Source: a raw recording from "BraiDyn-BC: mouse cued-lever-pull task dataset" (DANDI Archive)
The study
25 water-restricted, head-fixed mice learned over 15 sessions to pull a lever after a tone for water while the dorsal cortex was imaged. The same mice were also imaged at rest and, later, under anaesthesia with sensory stimuli.

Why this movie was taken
It is one of many resting-state recordings, not chosen for its content, and may be uneventful. Awake female VG1-GC#73 (VGluT1-Cre::Ai162, 123 days) was filmed, satiated, after training day 7. The lever was free; there were no tones or rewards. GCaMP6s in excitatory neurons reports population calcium, not single cells, through intact skull. Left: blue-excited fluorescence, fixed contrast. Right: blue minus violet dF/F against each pixel's 25th percentile in the clip, -5.6% (black) to +30.9% (white); brighter is more active. Some blood-flow signal may remain on vessels. Olfactory bulbs top, visual cortex bottom, left hemisphere left. The clip covers 0 to 59.4 s in 199 frames about 0.3 s apart, each averaging 9 raw frames, so faster changes are blurred. Scale not recorded. No pulls or licks were detected. Load-sensor body movement (2 s means, 1 = session average) was highest at 46-48 s (2.3), 34-36 s (1.8) and 10-12 s (1.2). No behavioural video is available.

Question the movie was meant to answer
How does activity across the dorsal cortex vary over time and between regions at rest, and does it relate to body movement?

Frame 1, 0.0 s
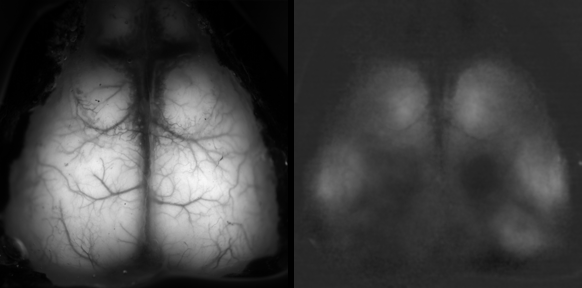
The system is the dorsal cortex of an awake, resting mouse, seen through intact skull: frontal motor areas behind the olfactory bulbs, somatosensory cortex farther back and to the side, and visual cortex at the rear. Excitatory neurons carry GCaMP6s, so each pixel pools calcium from many cell bodies and from the dendrites and axons around them. These areas exchange signals through thalamic loops and long-range cortical axons, and the corpus callosum links matching areas of the two hemispheres; in other mice this makes resting activity largely mirror-symmetric. With no tones or rewards, the recording asks how this internally generated activity shifts between regions, and whether it follows body movement.

At the start the cortex is moderately and unevenly active. Both frontal motor areas and both lateral somatosensory fields, probably including whisker or face cortex, are raised together, consistent with shared sensorimotor drive. Medial parietal cortex is near baseline, with a distinct low patch on the right, perhaps in trunk or limb cortex. Right posterior cortex, probably visual, is active without an equal left partner, so coupling is not complete. A single frame cannot show whether these patches are rising or decaying, and whisking could contribute unseen.

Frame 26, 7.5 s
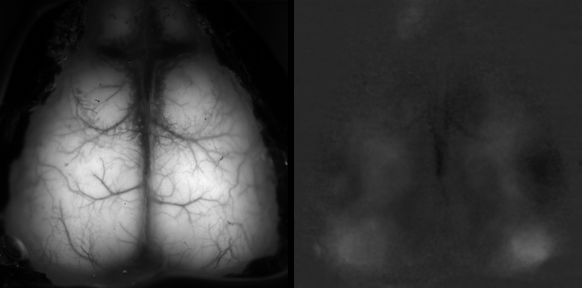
The dorsal cortex passes from a widespread active state into a quiet one, with regions switching at different times. By 1.2 s the motor, medial sensorimotor and visual areas are raised in both hemispheres, and the right limb/trunk patch that was low at the start has joined in. Right visual and retrosplenial cortex then fall while frontal cortex stays up and left visual cortex lingers. Both lateral somatosensory fields rise again near 3.3 s and more strongly at 4.5 s, probably through shared thalamic and callosal input. Around 5 s cortical activity collapses as the olfactory bulbs brighten, in a 2 s bin when body movement is slightly up (0.5 after 0.2), perhaps because sniffing drives mitral and tufted cells.

By 6.0 s almost the whole cortex lies below baseline, and the visual areas are lowest at 6.3 s. Visual cortex then rebounds, the right side first at 6.9 s and the left by 7.2 s, and both are already fading at 7.5 s. That speed favours a pause in excitatory firing over slow blood-flow change, though residual haemodynamics may contribute. The earlier right-only visual activity was transient: the left joined, then briefly outlasted it. Body movement is otherwise low, but whisking or eye movements could still drive these changes.

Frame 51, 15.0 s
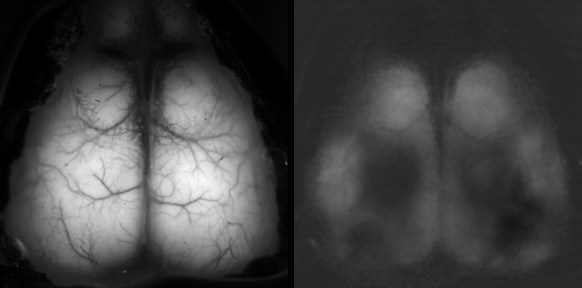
The cortex goes quiet, breaks into a sensory surge that ends weighted to the left hemisphere, and then returns to the pattern joining frontal motor and lateral somatosensory areas. At 8.1 s nearly all of it is below baseline. By 9.9 s nearly all dorsal areas are active, with distinct medial parietal peaks, probably limb cortex, in both hemispheres. Body movement was already rising in the 8-10 s bin (0.7) and was higher at 10-12 s (1.2), so paw or postural movement with sensory feedback is a likely contributor, though brightening along midline vessels suggests some blood signal. At 10.2-10.5 s activity concentrates in left limb, whisker-border and visual cortex; left visual cortex reaches about 12% while the right stays near 4%. Input from the right side of the body or the right visual field would fit, since these pathways cross. The olfactory bulbs rise with the same episode, perhaps through sniffing linked to movement.

By 11.4 s only left limb/trunk cortex stays raised, and by 11.7 s almost all cortex is below baseline again. At 12.6 s frontal and midline cortex, probably including retrosplenial, are active while the limb fields fall below baseline, more clearly on the right. Frontal and lateral fields then peak together at 13.8 s, drop sharply, and partly recover by 15.0 s. That symmetry fits callosal or shared thalamic drive, perhaps with whisking or orofacial movement; the load sensor is low (0.3).

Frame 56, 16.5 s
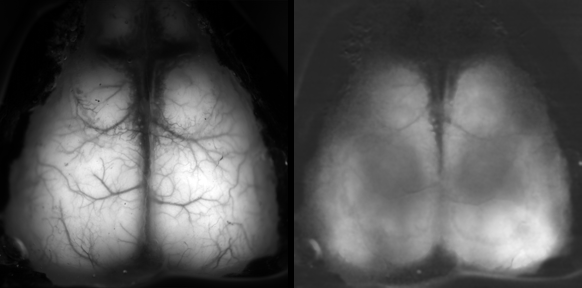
Visual cortex swings from a local low to strong activation, resembling the rebound seen at 6.3-7.2 s. At 15.3 s a patch in each posterior hemisphere, probably primary visual cortex, sits near baseline while its surroundings are active, as do both limb somatosensory fields. Activity then rises broadly. The left visual patch recovers first and is raised by 15.9 s, while the right is only refilling. By 16.2 s both posterior areas are active, and by 16.5 s the right one surges past the left, to about 25% against 14%.

So large a jump within about 0.3 s fits synchronised excitatory firing better than slow blood flow. The sequence suggests a release from shared inhibition or reduced thalamic drive, and the stronger right response may reflect input from the left visual field or lateralised feedback; eye movement is untested. Frontal, midline and lateral sensory areas are also raised, so arousal may contribute, yet limb fields stay comparatively low. The animal is still by the load sensor (0.2), and the midline sinus stays darker than the cortex beside it, so neither body movement nor a vessel artefact explains the surge.

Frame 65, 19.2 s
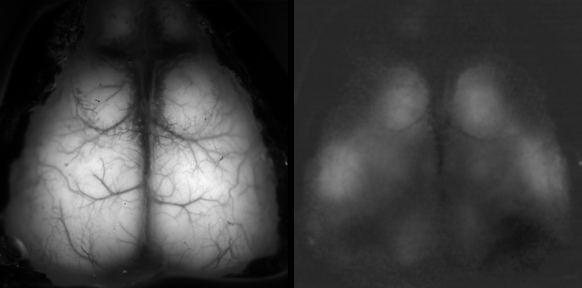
The cortex leaves its widespread active state and falls back to the frontal-lateral pattern seen near 13.8 s. Visual activity is brief: by 16.8 s the right surge has lost nearly half its height, leaving its strongest remnant along the border toward lateral somatosensory cortex, and by 17.7 s it is nearly gone. This may be a travelling wave, or simply areas decaying at different rates. GCaMP6s signals in cortical neurons of other mice halve in roughly 0.4-0.65 s [PMC4177405], so so steep a drop means firing fell abruptly.

By 17.4 s both primary visual fields are again lower than their surroundings, while the limb fields have risen a little, so limb and visual cortex can change independently. Medial posterior cortex lingers until 18.3 s, then fades. At 19.2 s frontal motor and lateral somatosensory areas remain active in both hemispheres, probably sustained by shared thalamic or callosal drive, while right visual cortex lies just below baseline. Post-activation inhibition could explain that undershoot, though residual blood signal is possible. The load sensor stays low (0.2); whisking is unmeasured.

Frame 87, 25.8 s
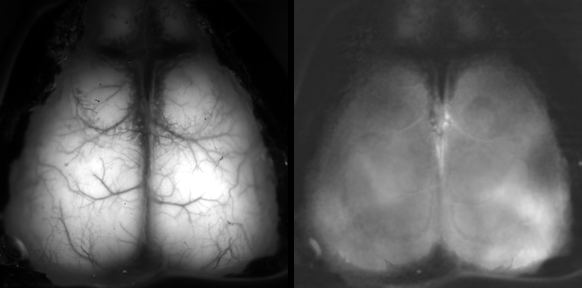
The cortex passes through a sequence of regional states into near-complete quiet, then reactivates almost everywhere. Frontal motor and lateral somatosensory fields are still active at 20.4 s, with the right whisker region strongest. By 21.3 s they have faded, limb cortex is slightly suppressed and both visual areas are up; by 21.9 s right visual cortex leads at about 11%.

From 22.5 s frontal cortex falls below baseline and the olfactory bulbs brighten, and by 23.7 s the frontal and lateral fields are down together while both limb fields stay raised. That shared fall suggests common withdrawal of thalamic or callosal drive. Body movement is slightly up in these bins (0.5 after 0.2), so the limb and bulb signals may reflect a small movement with sniffing.

At 24.3-24.6 s nearly all cortex is below baseline, resembling a synchronised pause in firing. Frontal, midline and left lateral cortex recover first, by 25.2 s. By 25.8 s activity is widespread, strongest along the right visual-somatosensory border and posterior edge. Release from the pause or an arousal surge could explain this, and movement may contribute, since it reaches the session average (1.0) in the bin that starts at 26 s. Bright midline vessels mean blood signal probably inflates the jump.

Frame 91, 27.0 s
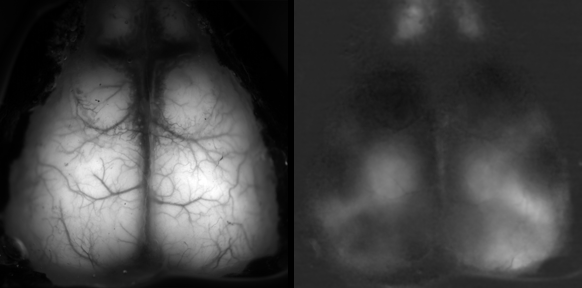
The cortex breaks out of its global activation into a posterior pattern, with limb and right visual-border areas staying active while frontal motor cortex shuts down. At 26.1 s mean cortical activity peaks (about 16%), and the right visual surge is strongest in an arc around the lateral and front edges of visual cortex, probably higher visual areas and the rear edge of whisker cortex. Both limb fields rise together, to about 24%. The left lateral face and whisker fields stay low, and the frontal fields reach less than 10%, so this is not a uniform arousal response.

By 27.0 s frontal cortex lies below baseline on both sides, while the limb fields and right arc decay more slowly, and a weaker left band mirrors that arc. Shared thalamic or callosal input may recruit both sides, with extra drive on the right. Body movement averages 1.0 in the 26-28 s bin, against 0.2-0.5 just before, so a limb or postural movement with sensory feedback is a good candidate. In other mice locomotion likewise drives paw cortex strongly and visual cortex at onset, with little net frontal gain [PMC10592480]. The olfactory bulbs brighten with this episode, perhaps through sniffing. The midline vessel signal fades by 26.7 s, so blood or motion probably boosted the peak.

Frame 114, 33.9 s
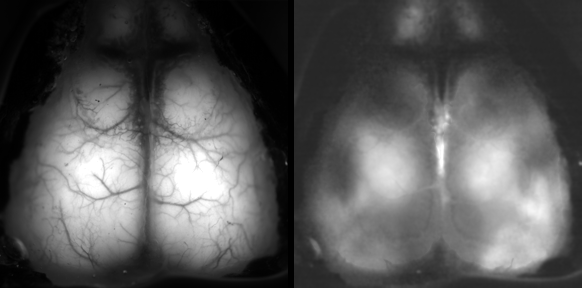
The cortex moves from suppression through several shifting, mostly weaker states into a strong limb-sensory and posterior activation. At 28.2 s frontal motor and lateral somatosensory areas lie below baseline, more extensively on the right, consistent with a shared withdrawal of excitatory drive. By 28.8 s frontal cortex fires again in both hemispheres, with a focal right limb patch, and by 29.1-29.4 s the left limb field matches it. Lateral and visual cortex then fall, and at 30.3 s little but medial posterior cortex is above baseline. Right visual cortex rises alone at 30.9 s. By 31.8 s limb cortex and left visual cortex are low, and by 32.7 s both medial frontal motor fields, the lateral fields, midline retrosplenial cortex and a right visual patch are active.

By 33.9 s both limb fields surge together to about 26%, along with the right visual-somatosensory border and posterior edge, while frontal cortex gains little, especially on the left. Body movement is already up in this bin (1.0 at 32-34 s) and rises to 1.8 in the next, so limb movement or postural adjustment, with sensory feedback plus arousal, would explain the surge; the 2 s bins cannot show whether cortex or body led. The olfactory bulbs brighten too, perhaps with sniffing. The intense midline vessel signal probably reflects blood, so the surge's size is uncertain.

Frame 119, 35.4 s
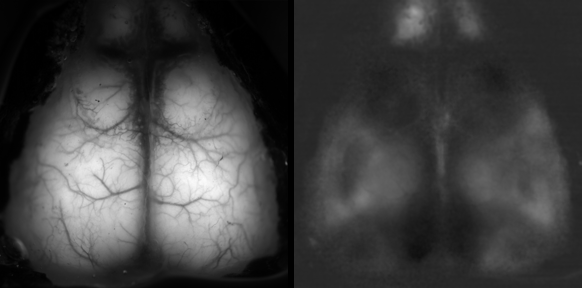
The limb-sensory surge crests and decays within the 34-36 s movement bin, so limb cortex does not stay strongly active throughout it. Both limb fields peak near 34.2 s, with the right visual-somatosensory border and posterior edge, then fade steeply after 34.5 s. A brief limb or postural movement with sensory feedback would fit, but the bin is too coarse to establish order. Frontal motor cortex gains only modest activity at 34.8 s (7-8%), so it barely takes part.

As limb cortex declines, lateral somatosensory cortex rises in both hemispheres by 34.8 s, encircling an elongated patch on each side, probably part of whisker cortex, that stays comparatively low. Drive may be passing from limb to face or secondary somatosensory areas. By 35.4 s frontal cortex is back at baseline and medial posterior cortex, probably including retrosplenial, is just below it, while limb and lateral cortex keep 5-9% and the olfactory bulbs are at their brightest, about 1 s after the limb peak. Firing probably fell broadly; the midline vessel signal fades too, so blood or motion may exaggerate the fall.

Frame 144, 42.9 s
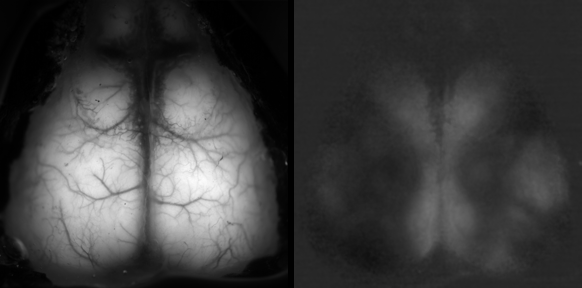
The cortex recovers from its post-movement quiet through a visual surge and the familiar frontal-lateral state, then settles into a midline network. At 36.3 s about nine-tenths of dorsal cortex is below baseline. Visual cortex then fires on both sides, peaking at 37.2-37.5 s near 10-11% and slightly stronger on the left, while limb cortex stays near baseline. By 37.8 s activity has returned broadly, and at 39.0 s it is strongest in frontal motor and lateral somatosensory fields on both sides, again suggesting shared thalamic or callosal drive. Visual and left limb cortex join at 39.9 s.

All of this collapses by 40.5 s as the olfactory bulbs faintly brighten, in a bin of slightly raised movement (0.7), and by 41.1 s almost the whole cortex is below baseline. By 41.7 s medial frontal and retrosplenial cortex form a continuous active band while both limb fields and right visual cortex are suppressed. A broader pulse passes at 42.0 s and right visual cortex at 42.3 s, but the band persists at 42.9 s, with limb suppression easing and a right lateral sensory field joining. The sinus is no brighter than the flanking cortex, so neuronal activity is more likely than vessel signal. These medial areas belong to the default-mode-like network described in awake rodents [PMC3220684], so this may be an internally driven state; the mouse is still (0.2) from 42 s.

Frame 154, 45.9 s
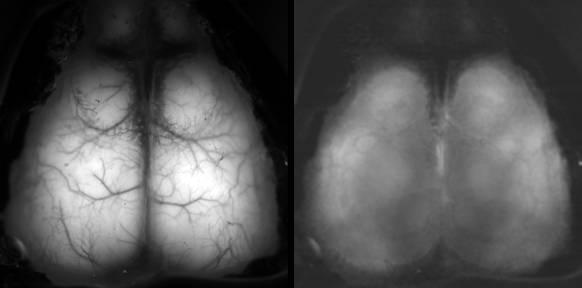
The cortex drops its midline network, goes briefly quiet, and then builds in stages to near-global activation on the verge of the clip's highest movement bin (46-48 s). By 43.5 s medial frontal and retrosplenial activity has collapsed and anterior lateral cortex is below baseline, leaving mainly a right visual patch. Frontal motor and lateral somatosensory fields begin to rise at 43.8 s. By 44.4-45.0 s they are sharply focal and matched across hemispheres, with weaker limb patches joining. The lateral foci probably represent face or mouth cortex, so whisking or orofacial movement with motor-sensory feedback is plausible.

After a small dip at 45.6 s, activity by 45.9 s has spread along the lateral cortex and nearly everywhere else, while the focal lateral peaks blur and medial visual cortex stays relatively low. This could be rising arousal. Unlike the limb-led surge at 33.9 s, this one begins frontal-laterally, so movement periods do not share one cortical entry pattern. The load sensor is at its lowest so far (0.1 at 44-46 s), so the build-up precedes any large body movement; it may be preparatory, but similar episodes passed without one. The sinus flares only at 45.9 s, suggesting blood or motion inflates that last step.

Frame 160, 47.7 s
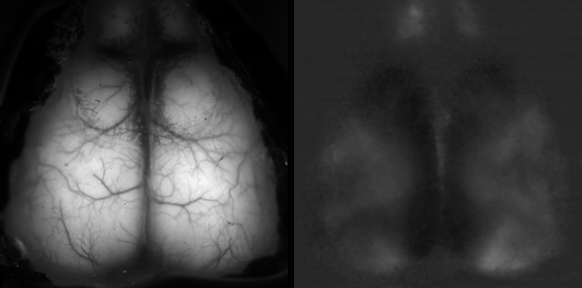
The cortex reaches near-global activation as strong as the 26.1 s peak within the highest movement bin, then shuts down before the bin ends. Limb and posterior visual fields strengthen by 46.2 s. At 46.5 s a compact area of right lateral cortex, probably the rear part of whisker barrel cortex, fires intensely (about 30%), while the matching left patch stays lower than its surroundings through 47.1 s. Callosal coupling therefore does not enforce symmetry here; in other mice the two barrel cortices are less correlated during whisking [PMC8253780]. Left-whisker contact or deflection could drive the right side through crossed thalamic input, perhaps with interhemispheric inhibition on the left, but whiskers are unseen. The focus dims slightly by 46.8 s as surrounding cortex peaks, so it is not simply the sinus flare, which is largest then and suggests blood signal.

Frontal and medial posterior cortex fall first, at 47.1 s, while visual areas persist, more strongly on the right. By 47.7 s frontal and medial posterior cortex are below baseline. As at 34-36 s, strong activity ends within the movement bin. The olfactory bulbs brighten with this movement while frontal cortex is still active, so they do not require its silence; sniffing could explain this.

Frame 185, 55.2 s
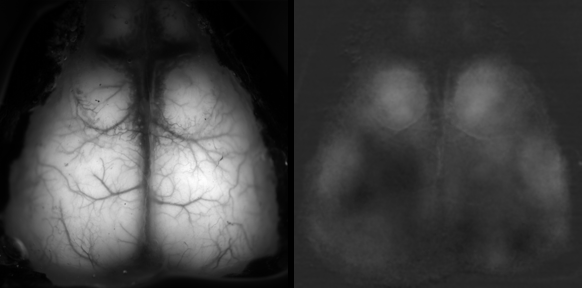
The cortex falls into suppression just after the strongest movement bin, then rebuilds through several regional states. At 48.6 s almost all of it lies below baseline. By 48.9 s anterolateral frontal cortex and the posterior edge are already recovering, while somatosensory and medial cortex stay low on both sides, deepest in right lateral cortex, near the probable whisker area that fired intensely at 46.5 s. Local inhibition or adaptation after that firing would fit, but blood volume rises about 1.5 s after neuronal activity in other mice [PMC10592480], so imperfectly removed haemoglobin absorption may deepen the low.

By 50.1 s frontal and retrosplenial cortex are raised with a right lateral focus, and at 50.4 s both frontal motor fields peak at about 17% with the lateral fields while limb cortex stays at baseline; the mouse is still (0.1), so this burst needs no body movement. Paired posterior visual patches follow at 51.3-51.6 s and both limb fields at 52.2 s. At 53.7-54.0 s the right lateral and visual-border areas reach about 13% over a moderately active cortex, another right-sided event. By 54.9 s most cortex is below baseline again, and at 55.2 s the symmetric frontal-lateral state returns, probably through shared thalamic or callosal drive, while left limb cortex and a right visual patch stay near or below baseline.

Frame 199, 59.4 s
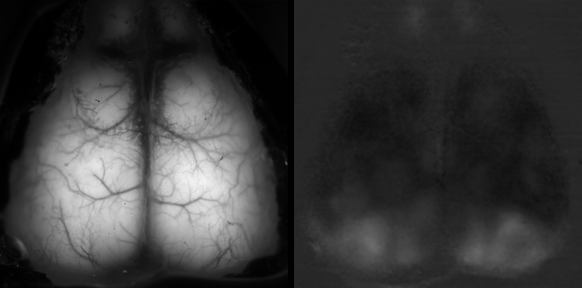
The cortex runs through one more cycle of its regional states and ends with visual cortex active almost alone. The frontal-lateral state peaks at 55.5 s, when both frontal motor fields reach about 20%, their strongest in the clip, and is gone by 56.1 s as the olfactory bulbs brighten; body movement is slightly up in that bin (0.5). Visual cortex, mainly the left, outlasts it, and by 56.7 s frontal and lateral somatosensory areas are below baseline. At 57.3 s medial frontal and retrosplenial cortex are weakly raised again, together with left visual cortex, partly recalling the midline network seen near 42 s. A right lateral patch, probably whisker cortex, falls below baseline at 57.9-58.2 s while its left partner is active, then rises by 58.5 s together with the left, suggesting brief local inhibition and a shared recovery.

At 59.1 s both visual areas surge, the left more strongly (about 9% against 6%), and by 59.4 s they are starting to fade while frontal and somatosensory cortex drop below baseline. Separate visual thalamic or eye-movement-related drive could explain this. The load sensor stays low (0.2-0.3 from 56 s), so body movement alone probably does not set these transitions, though whisking and sniffing remain unmeasured.

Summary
In the resting dorsal cortex, excitatory populations fire in shifting regional coalitions, probably coordinated by thalamic loops, callosal axons and arousal. GCaMP6s showed several recurring states. Frontal motor and lateral somatosensory areas rose together in both hemispheres (0, 13.8, 20.4, 39.0, 45.0, 50.4 and, most strongly, 55.5 s). Limb cortex led a surge at 33.9 s. Medial frontal and retrosplenial cortex formed a midline band near 42 s and, weakly, at 57.3 s. Visual cortex surged at 16.5 s, mainly on the right, in both hemispheres at 37.2 s, and was almost the only active region at 59.1-59.4 s. Broad activations (9.9, 16.5, 25.8-26.1, 33.9, 45.9-46.8 s) alternated with widespread lows (8.1, 24.3-24.6, 36.3, 41.1, 48.6 s). Baseline is each pixel's own low quartile, so a low means less active than usual, not silent. Most transitions took about 0.3 to 2 s, suggesting abrupt changes in population firing, although GCaMP decay slows the apparent declines. Matching frontal, limb and retrosplenial areas rose and fell almost as one (left-right correlation 0.95 or more); visual and whisker cortex were looser (about 0.8). Midline vessel flares during movement show that blood signal, or tissue motion that side-to-side alignment would miss, inflated some peaks, and residual haemoglobin absorption may deepen some lows.

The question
The movie answers the first half clearly, for this clip: resting activity varies within seconds, and regions combine differently rather than rising and falling as one. The 0, 16.5, 33.9, 45.9 and 59.4 s frames show distinct combinations. The relation to movement depends on region. Across the thirty 2 s bins, movement correlates most with the olfactory bulbs (r = 0.85), moderately with limb cortex (about 0.5) and hardly or negatively with frontal motor cortex (about -0.2). The limb relation comes from the larger movements: surges at 9.9, 26.1, 33.9-34.5 and 46.2-46.8 s all fall in or beside bins of 1.0 or more, and without the three largest the correlation vanishes. Strong activity at 16.5 s and the frontal-lateral bursts at 13.8 and 50.4 s came while the animal was still. Two other awake mice of this dataset show the same order: bulbs and limb cortex positive, frontal negative. In other work locomotion likewise drives paw cortex, while frontal cortex fluctuates most at rest [PMC10592480]. Two-second bins cannot establish order or cause.

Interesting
1. Right visual cortex and its lateral border dominated the largest posterior surges (16.5, 26.1, 33.9, 54.0 s), but the left led at 10.5, 37.2 and 59.1 s. The right exceeded the left by more than 3 percentage points in 44 of 199 frames, the reverse in 11. Left-field input, an eye-movement bias or uneven optics could explain this. I am fairly sure of the bias here, but not of its cause. Eye tracking, darkness and repeat sessions would test it.

2. The olfactory bulbs brightened in every bin where movement reached 0.5 or more (about 5, 10.5, 22-24, 26.7, 34-35, 40.2, 46.8 and 55.8 s), lagging limb cortex by about 0.3-0.6 s. Sniffing that accompanies movement is a likely cause, with blood flow or brain motion as alternatives. I am confident of the link to movement and much less of the mechanism. Respiration recording and calcium-independent fluorescence controls would test this.

3. A widespread cortical low followed each of the eight main bulb peaks within about 0.3 to 1.8 s. Across them, mean activity fell from about 9% just before the bulb peak to about -1% within 1.2 s. Post-activation inhibition, a drop in arousal after a movement, or delayed blood absorption could explain it. My confidence is moderate for the pattern and low for the mechanism. Finer movement, pupil and blood-volume traces would separate these.

